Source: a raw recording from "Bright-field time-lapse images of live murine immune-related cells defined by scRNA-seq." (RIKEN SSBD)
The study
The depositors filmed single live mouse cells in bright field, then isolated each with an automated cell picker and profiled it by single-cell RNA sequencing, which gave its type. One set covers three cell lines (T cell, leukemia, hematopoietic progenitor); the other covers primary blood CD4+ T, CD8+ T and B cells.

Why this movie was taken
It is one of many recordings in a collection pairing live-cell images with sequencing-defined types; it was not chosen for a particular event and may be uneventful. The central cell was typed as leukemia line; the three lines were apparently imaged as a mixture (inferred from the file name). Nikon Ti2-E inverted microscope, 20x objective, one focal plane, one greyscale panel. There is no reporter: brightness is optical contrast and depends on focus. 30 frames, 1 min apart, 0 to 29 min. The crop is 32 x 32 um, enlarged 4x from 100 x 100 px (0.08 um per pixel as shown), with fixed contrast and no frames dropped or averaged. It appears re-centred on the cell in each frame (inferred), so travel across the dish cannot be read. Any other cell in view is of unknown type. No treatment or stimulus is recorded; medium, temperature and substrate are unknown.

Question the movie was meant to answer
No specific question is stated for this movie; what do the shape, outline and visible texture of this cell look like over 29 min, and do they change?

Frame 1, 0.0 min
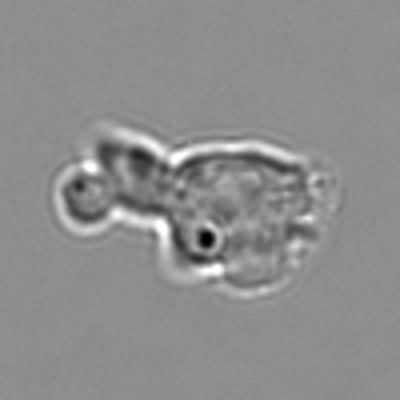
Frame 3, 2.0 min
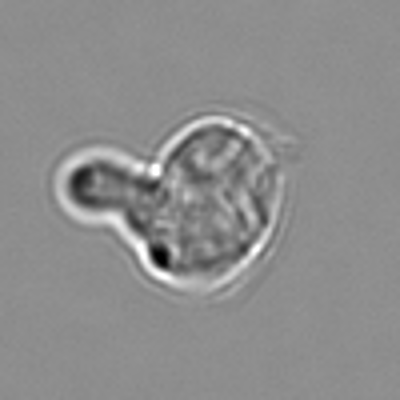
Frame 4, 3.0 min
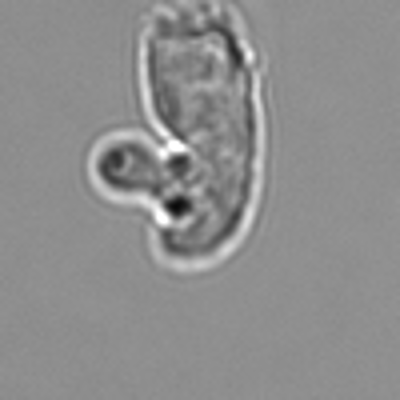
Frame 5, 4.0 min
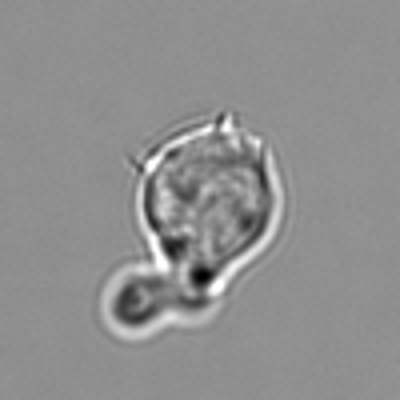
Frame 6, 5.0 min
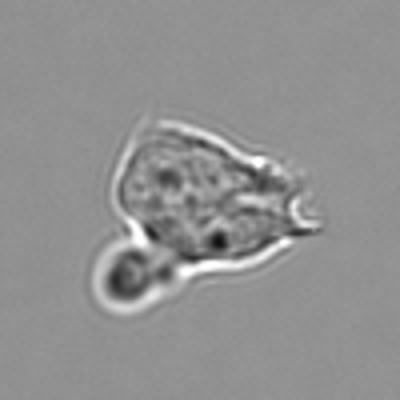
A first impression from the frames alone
Abandoned fronts are repeatedly emptied into a second rear lobe and absorbed, while the knob keeps its size. Seen: two-lobed rears appear at 4 min, 21-22 min and 26-27 min, each after a front switch, and each returns to a single knob of about 4-5 um within 1-2 min. The rear at 0-1 min already has a knob plus an angular lobe that smooths into one finger by 2 min, so the movie probably opens just after an unseen switch; the notes read that lobe only as a stalk. Inference: front switching may end in a stereotyped disposal route, in which cytoplasm is squeezed out, the lobe shrinks beside the uropod and its membrane is returned forward. A stable knob despite repeated mergers means material must leave it or bypass it.

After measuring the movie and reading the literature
Discarded cell fronts shrink beside the tail
In one crawling mouse leukemia cell, two of five candidate discarded lobes could be followed as they shrank to a small bump beside the tail and disappeared over about three to five minutes, which looks like ordinary retraction next to a lasting tail.

First, what is missing. Volume, membrane flow, myosin or ROCK dependence and faster sampling cannot be tested here, and I made no unbiased tally of all front switches. The proposed disposal route is therefore untested; only outlines are seen.

The cell crawls with a ruffled, changing front and a lasting tail knob. Of five candidate episodes, two show a lobe shrinking beside the knob and merging. From 19 to 22 min a lower arm falls from about 61 to 50, 34 and 10 um2 of projected area, and a single round knob remains by 24 min. At 25 min the right arm, where the ruffled front was a minute earlier, is smooth; it falls from about 61 to 29, 15 and a 12 um2 stalk by 28 min. These falls exceed the uncertainty of my hand-placed cuts. Disposal takes about 3-5 min, not 1-2.

Three of five are weak. The 4 min lobe comes from a bulge holding a granule that had lain on the tail side, so it may be flank. The 0-1 min lobe has no filmed past. Two lobes at 16 min are gone at 17 min with no passage resolved.

The knob's edge is 4.38 um wide on average, as the reader said, and changes by 0.25 um or less across both clear episodes. Over the whole film it rises from 4.09 to 4.65 um. Halo width does not change, but halo height does, so optics may contribute. Near constancy does not require material to bypass the knob, because most of each lobe's area is lost before it merges.

Could imaging produce this? Nothing was averaged, but one focal plane projects a changing 3D shape. Whole-cell projected area drops by about a quarter at 22 min and a sixth at 26 min, so flattening and rounding contribute to the area losses. One-minute sampling and recentring hide the path and whether the tail is fixed.

None of five other movies shows the passage, including three leukemia cells. Only two keep a tail knob and neither makes large split fronts, so this is a weak negative. My first version had swapped the T-cell and progenitor movies; this is corrected.

The simplest reading is ordinary retraction of a losing front next to a lasting tail. The nearest opened paper, on HL60 cells, shows a losing front committed to ROCK-linked full retraction; dendritic cells and Dictyostelium also retract losing arms. What is left is where the last remnant merges, in two episodes of one cell.

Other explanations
1. Stereotyped disposal route with membrane returned forward: about 7%. For: 2 clear repeats at the same knob, whose edge diameter stays within 0.25 um across each. Against: 3 of 5 candidate episodes unclear, 0 of 5 other movies, and no membrane readout. 2. Folds, flattening or out-of-plane overlap read as lobes: about 13%. For: whole-cell projected area falls from 186-198 um2 (19-21 min) to 139 (22 min) and from 187 to 155 (25-26 min), so height must change too; out-of-focus folds occur at 8 and 15 min. Against: at 20-22 and 25-27 min the lobes have a continuous halo and a notch against the knob. 3. New bleb or tail outgrowth: about 5%. Against: in the 2 clear episodes the lobe is the continuation of a larger arm one frame earlier. It fits the 4 min lobe as well as an abandoned front does. 4. Knob rise as uptake versus optics: cannot tell; halo width is unchanged but peak height rises.

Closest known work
Nearest: PMC10150694 (opened, passages): HL60 neutrophil-like cells with competing fronts; the losing front stalls and retracts, with myosin accumulating there and ROCK limiting its response until retraction completes. Same: one front wins and the other retracts fully. Different: bifurcating channels and chemotaxis; passages read do not describe merging beside a tail knob. What is left as new: only the place and look of the last step (a remnant lobe at the tail neck), in 2 episodes of 1 cell. PMC7265309 (opened): dendritic cells retract loser protrusions through microtubule loss and RhoA/Lfc contractility; larger cells, imposed geometry. PMC2668753 (opened): Dictyostelium Y-splits with one arm retracted; about 40% of pseudopods lost; no uropod fate in passages read. PMC9763939 (opened): confined B-leukemia lines with marked uropods and Rab11 vesicles there; no losing-front fate in passages read. PMC5614560 (opened): 3D neutrophil pseudopod life cycle up to retraction. PMC2808253 (abstract only): T-cell uropod stability needs microtubules.

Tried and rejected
Disk-opening lobe detection did not separate lobes from body. Score-based circle fit gave 2.9-6.1 um, jumping between inner and outer edges. Halo-ridge fit kept after dropping overlay-rejected frames, and checked by an edge and halo-width measure. My first reading that the knob is simply not constant was narrowed: it is near constant across each clear episode but drifts over the film. Repeat or splice check negative. Nine searches in all, one of them for a source paper: no title or abstract returned described a losing front merging beside a uropod.

